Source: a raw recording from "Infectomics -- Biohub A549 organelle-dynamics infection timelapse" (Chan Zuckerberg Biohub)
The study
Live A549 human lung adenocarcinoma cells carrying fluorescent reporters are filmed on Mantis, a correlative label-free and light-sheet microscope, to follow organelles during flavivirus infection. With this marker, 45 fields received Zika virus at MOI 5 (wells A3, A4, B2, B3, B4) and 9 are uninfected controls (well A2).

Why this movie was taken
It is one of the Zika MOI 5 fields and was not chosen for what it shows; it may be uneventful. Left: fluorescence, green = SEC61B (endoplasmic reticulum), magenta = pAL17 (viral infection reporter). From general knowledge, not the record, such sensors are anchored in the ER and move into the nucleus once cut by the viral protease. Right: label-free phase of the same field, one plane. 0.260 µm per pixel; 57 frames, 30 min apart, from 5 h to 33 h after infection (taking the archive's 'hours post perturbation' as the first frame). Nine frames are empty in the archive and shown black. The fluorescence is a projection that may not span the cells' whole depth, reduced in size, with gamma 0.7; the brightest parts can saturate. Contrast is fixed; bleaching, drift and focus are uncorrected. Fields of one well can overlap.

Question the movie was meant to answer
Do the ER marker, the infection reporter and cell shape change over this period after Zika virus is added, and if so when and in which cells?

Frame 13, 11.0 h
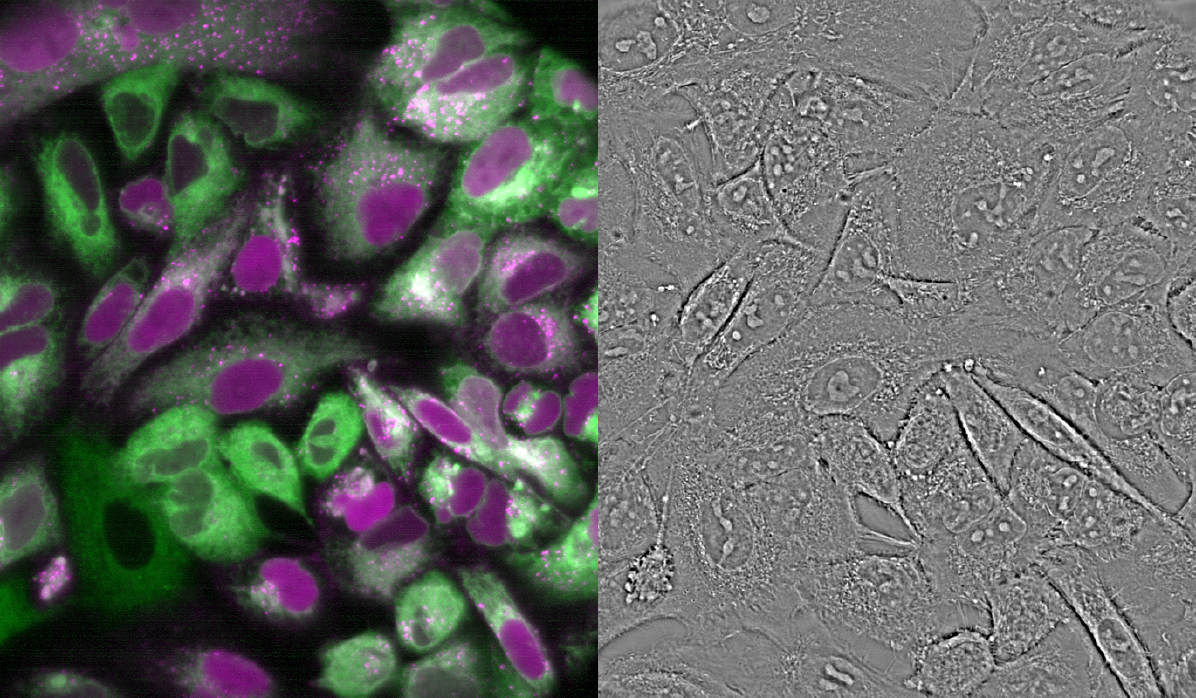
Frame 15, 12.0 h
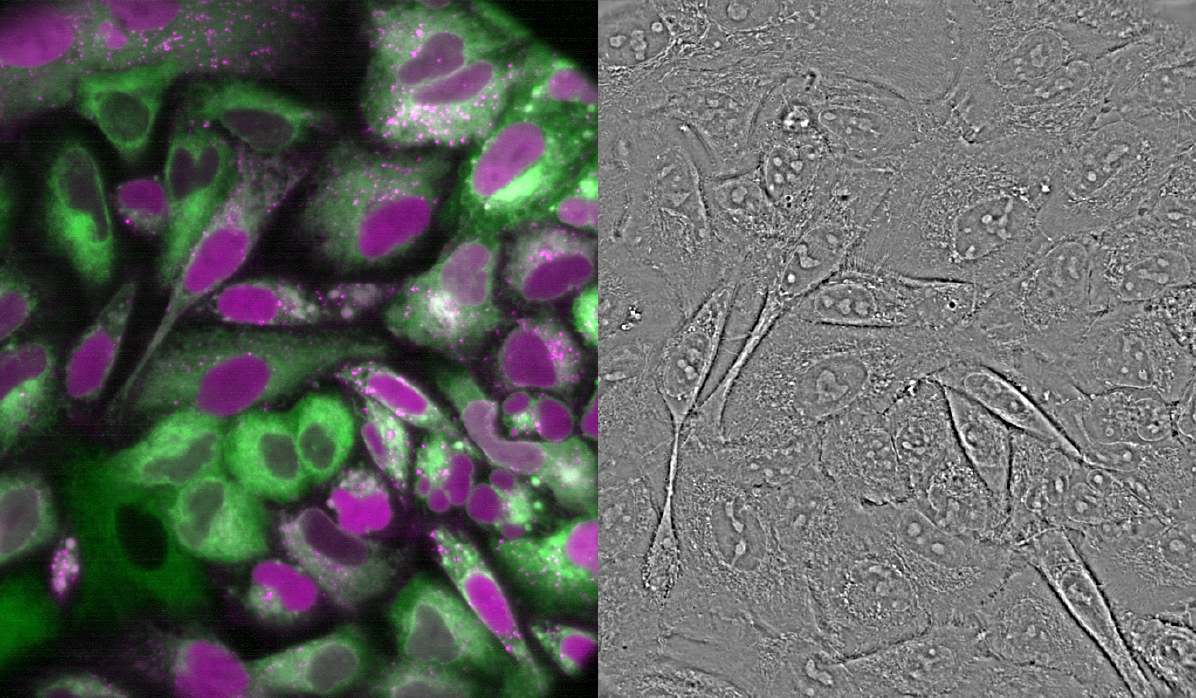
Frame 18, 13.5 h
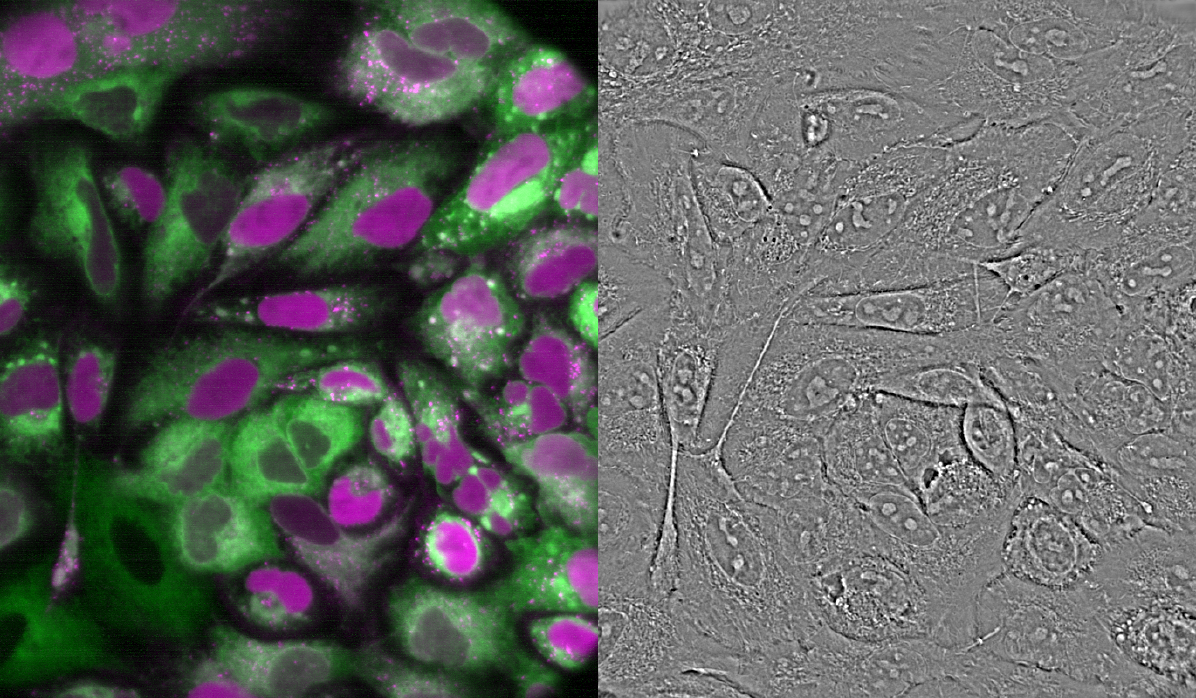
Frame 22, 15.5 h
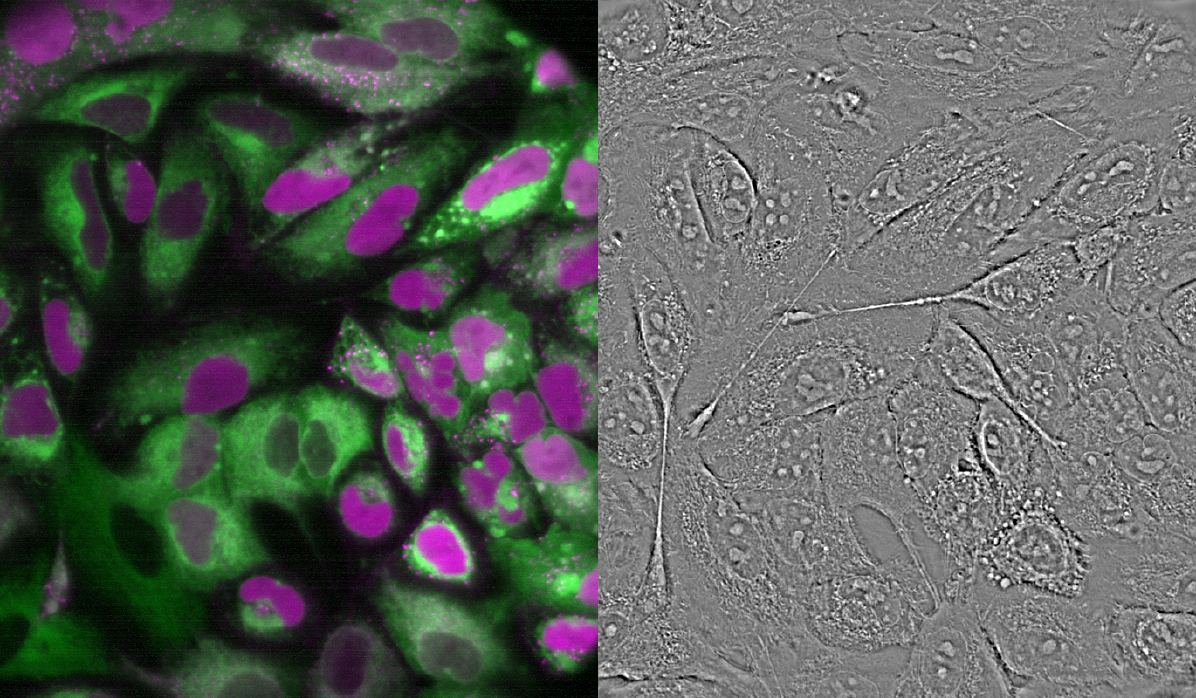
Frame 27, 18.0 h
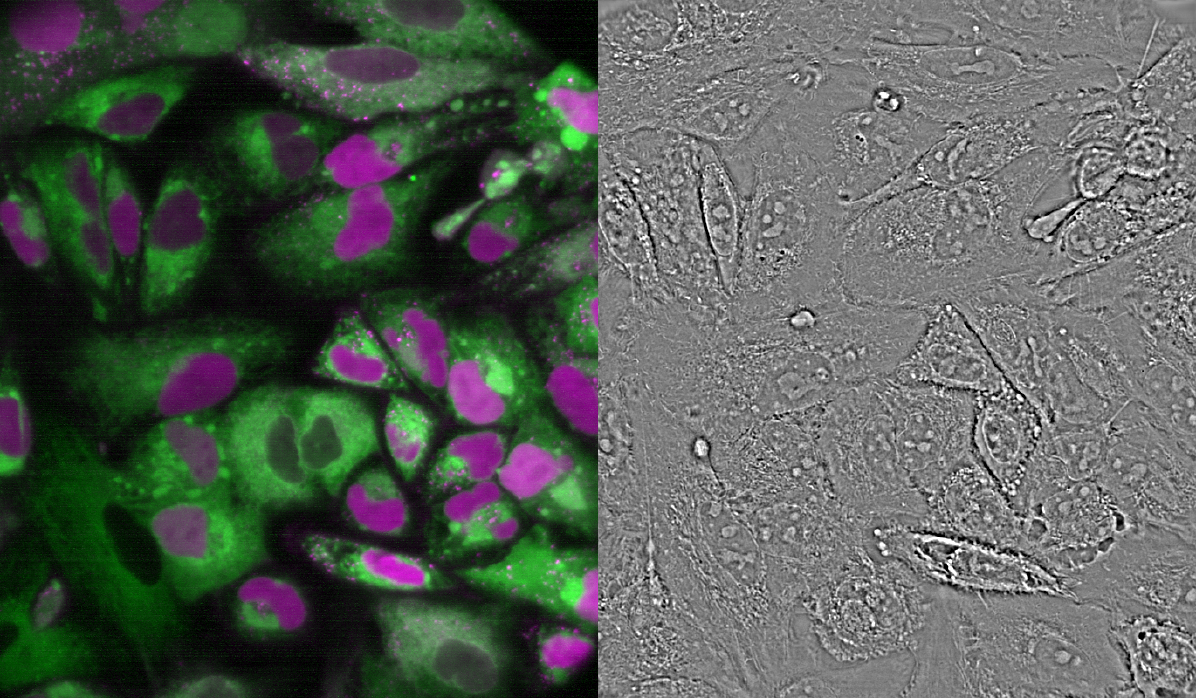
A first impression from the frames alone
Two neighbouring mothers give sister pairs with opposite outcomes. Seen: two similar, touching SEC61B-rich cells at 5 h each divide. Daughters of the 8.0 h division gain nuclear reporter and uneven SEC61B over the next half day. Daughters of the 10.5-11 h division keep dim nuclei, even ER and spread bodies to 33 h while touching converted and dying cells. Earlier measurements put the nuclear ratio of the followed sister at 0.6-0.75. Both refractory sisters agree, which suggests a state set in the mother, such as escape from the inoculum or a heritable antiviral state. High SEC61B alone does not explain it because the neighbouring lineage converted. A single pair could be chance.

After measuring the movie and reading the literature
Two neighbouring dividing cells leave differently fated daughters
In one dish given Zika virus, both daughters of one cell switched on an infection sensor while both daughters of its neighbour did not for 22 hours, but another pair in the same field split, so it is untested whether the mother sets her daughters' fate.

What is missing comes first: sister agreement was not compared with unrelated neighbours, tracing was not blind or exhaustive, and no viral protein is stained. The cause is therefore untested.

Zika's protease is expected to cut the ER-anchored sensor so that its fluorescent part enters the nucleus (general knowledge). The claim concerns two touching, ER-bright A549 cells. The pixels bear it out for one pair against one pair. The left cell divided at 8.0 h, the right at 10.5-11 h. Before 10 h the nucleus-to-cytoplasm ratio was 0.73-1.0 in both lineages. The lower daughter of the first rose to 5.7 at 20 h and 23 at 33 h; the upper reached 5-10 from 22 h, mainly by losing ER sensor, as its nuclear gain was small. The second cell's daughters stayed at 0.42-0.85 from 18 h, near the 0.46-0.73 of eight apparently well-placed uninfected nuclei, measured by a slightly different method. They kept ER-bound sensor. Some early and edge readings exceeded 1, in cells with dark nuclei, where the cytoplasm disc was badly placed; these are listed in the details. A tiny final uptick in both nuclei cannot be excluded as a late start.

Did the mother set the outcome? I scored ten sister pairs in four Zika movies, six by eye only. Nine matched while both sisters were visible and one split. Four of the nine both switched early or ordinarily, which is weak evidence where most cells switch. Five pairs were unswitched at about 20 h; three could be followed to an outcome in both sisters. One stayed unswitched to 33 h (this finding), one switched together at about 22 h (B4), and one split: a pair born at 6.5 h at the top edge of this same field, in which one sister passed a ratio of 2 at 28 h and 6 at 33 h while the other kept a dark nucleus. The other two pairs were cut short, one by a cell death without switching and one by the image edge (B2).

The simplest reading, inferred, is that daughters share the mother's infection status at division and later infection is individual. Chance remains a serious rival. A heritable antiviral state is possible but poorly supported, because unswitched pairs often did not stay together.

Inherited susceptibility is already reported for adenovirus in A549 and heritable interferon-responder fates in fibroblasts; a similar sensor was filmed in dengue. What is left as new is a small descriptive set of filmed Zika sister pairs. Blind tracing over all 45 fields with neighbours as the null would decide.

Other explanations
1. Chance with after-the-fact selection (about 25%). For: n = 1 contrast, picked because it looked opposite; pairs not exhaustively listed; unconverted cells may be the ones that still divide late. Against: two more pairs unswitched while both visible (this field, B2). 2. Heritable antiviral or low-permissive state (about 10%). For: unswitched sisters lie beside converted and dying cells for most of a day. Against: of 3 fully followed late-unswitched pairs only 1 stayed so; one split; nothing reads interferon or receptors. 3. Infected but sensor not cut or not imported (about 5%). For: no viral stain; the right daughter of the third pair fragmented at 28 h without switching. Against: even, spread ER and sensor ratio like uninfected nuclei. High SEC61B as a protector is not supported as a full explanation (the equally bright neighbour converted), but both lower unswitched pairs were SEC61B-rich.

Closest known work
Nearest: PMC11542551 (opened, passages): fluctuation analysis in A549 with adenovirus, clonal variation (mean CV 0.259) above technical noise (0.115), taken as at least transiently heritable susceptibility. Same: cell line, inherited infection outcome. Differs: other virus, clones rather than filmed sisters. Left as new: filmed Zika sister pairs, descriptive only. PMC9910831 (opened, passages): transiently heritable interferon first-responder fates in mouse fibroblasts; presumed sisters respond together in 22.85% and singly in 77.15%. Differs: poly(I:C), sisters inferred. PMC9640912 (opened, passages): ER-anchored protease-released nuclear reporter filmed in dengue infection. Differs: no daughters in the passages read. Not opened, abstract only: PMC6418128 (sister-correlated transcription), PMC7290589 (interferon restricts Zika in A549).

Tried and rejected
Tests needed and not run: sister agreement against unrelated neighbours; blind, exhaustive lineage tracing; count of the converted fraction; segmentation in place of hand discs; viral or interferon stain (impossible here). Tests run that went against the reading: absolute sister agreement (fails, top-edge pair); stable unswitched state (1 of 3 fully followed pairs). Artefacts: frame 9 alone is empty and falls between the two divisions. Sensor absence rejected for the unswitched pair. Projection: it may miss part of the depth, and ER above or below a nucleus can raise the nuclear reading, so absolute ratios are soft; it is unlikely to create the contrast, since touching cells in the same frames differ by about 10-40 fold in ratio at 33 h and the converted cells lose ER sensor. Gamma inversion and saturation can distort bright nuclei. Bleaching lowers all signals and could hide a weak late rise. Half-hour sampling limits timing. SEC61B granularity (disc CV) was noisy and did not separate the pairs, so uneven ER rests on viewing.

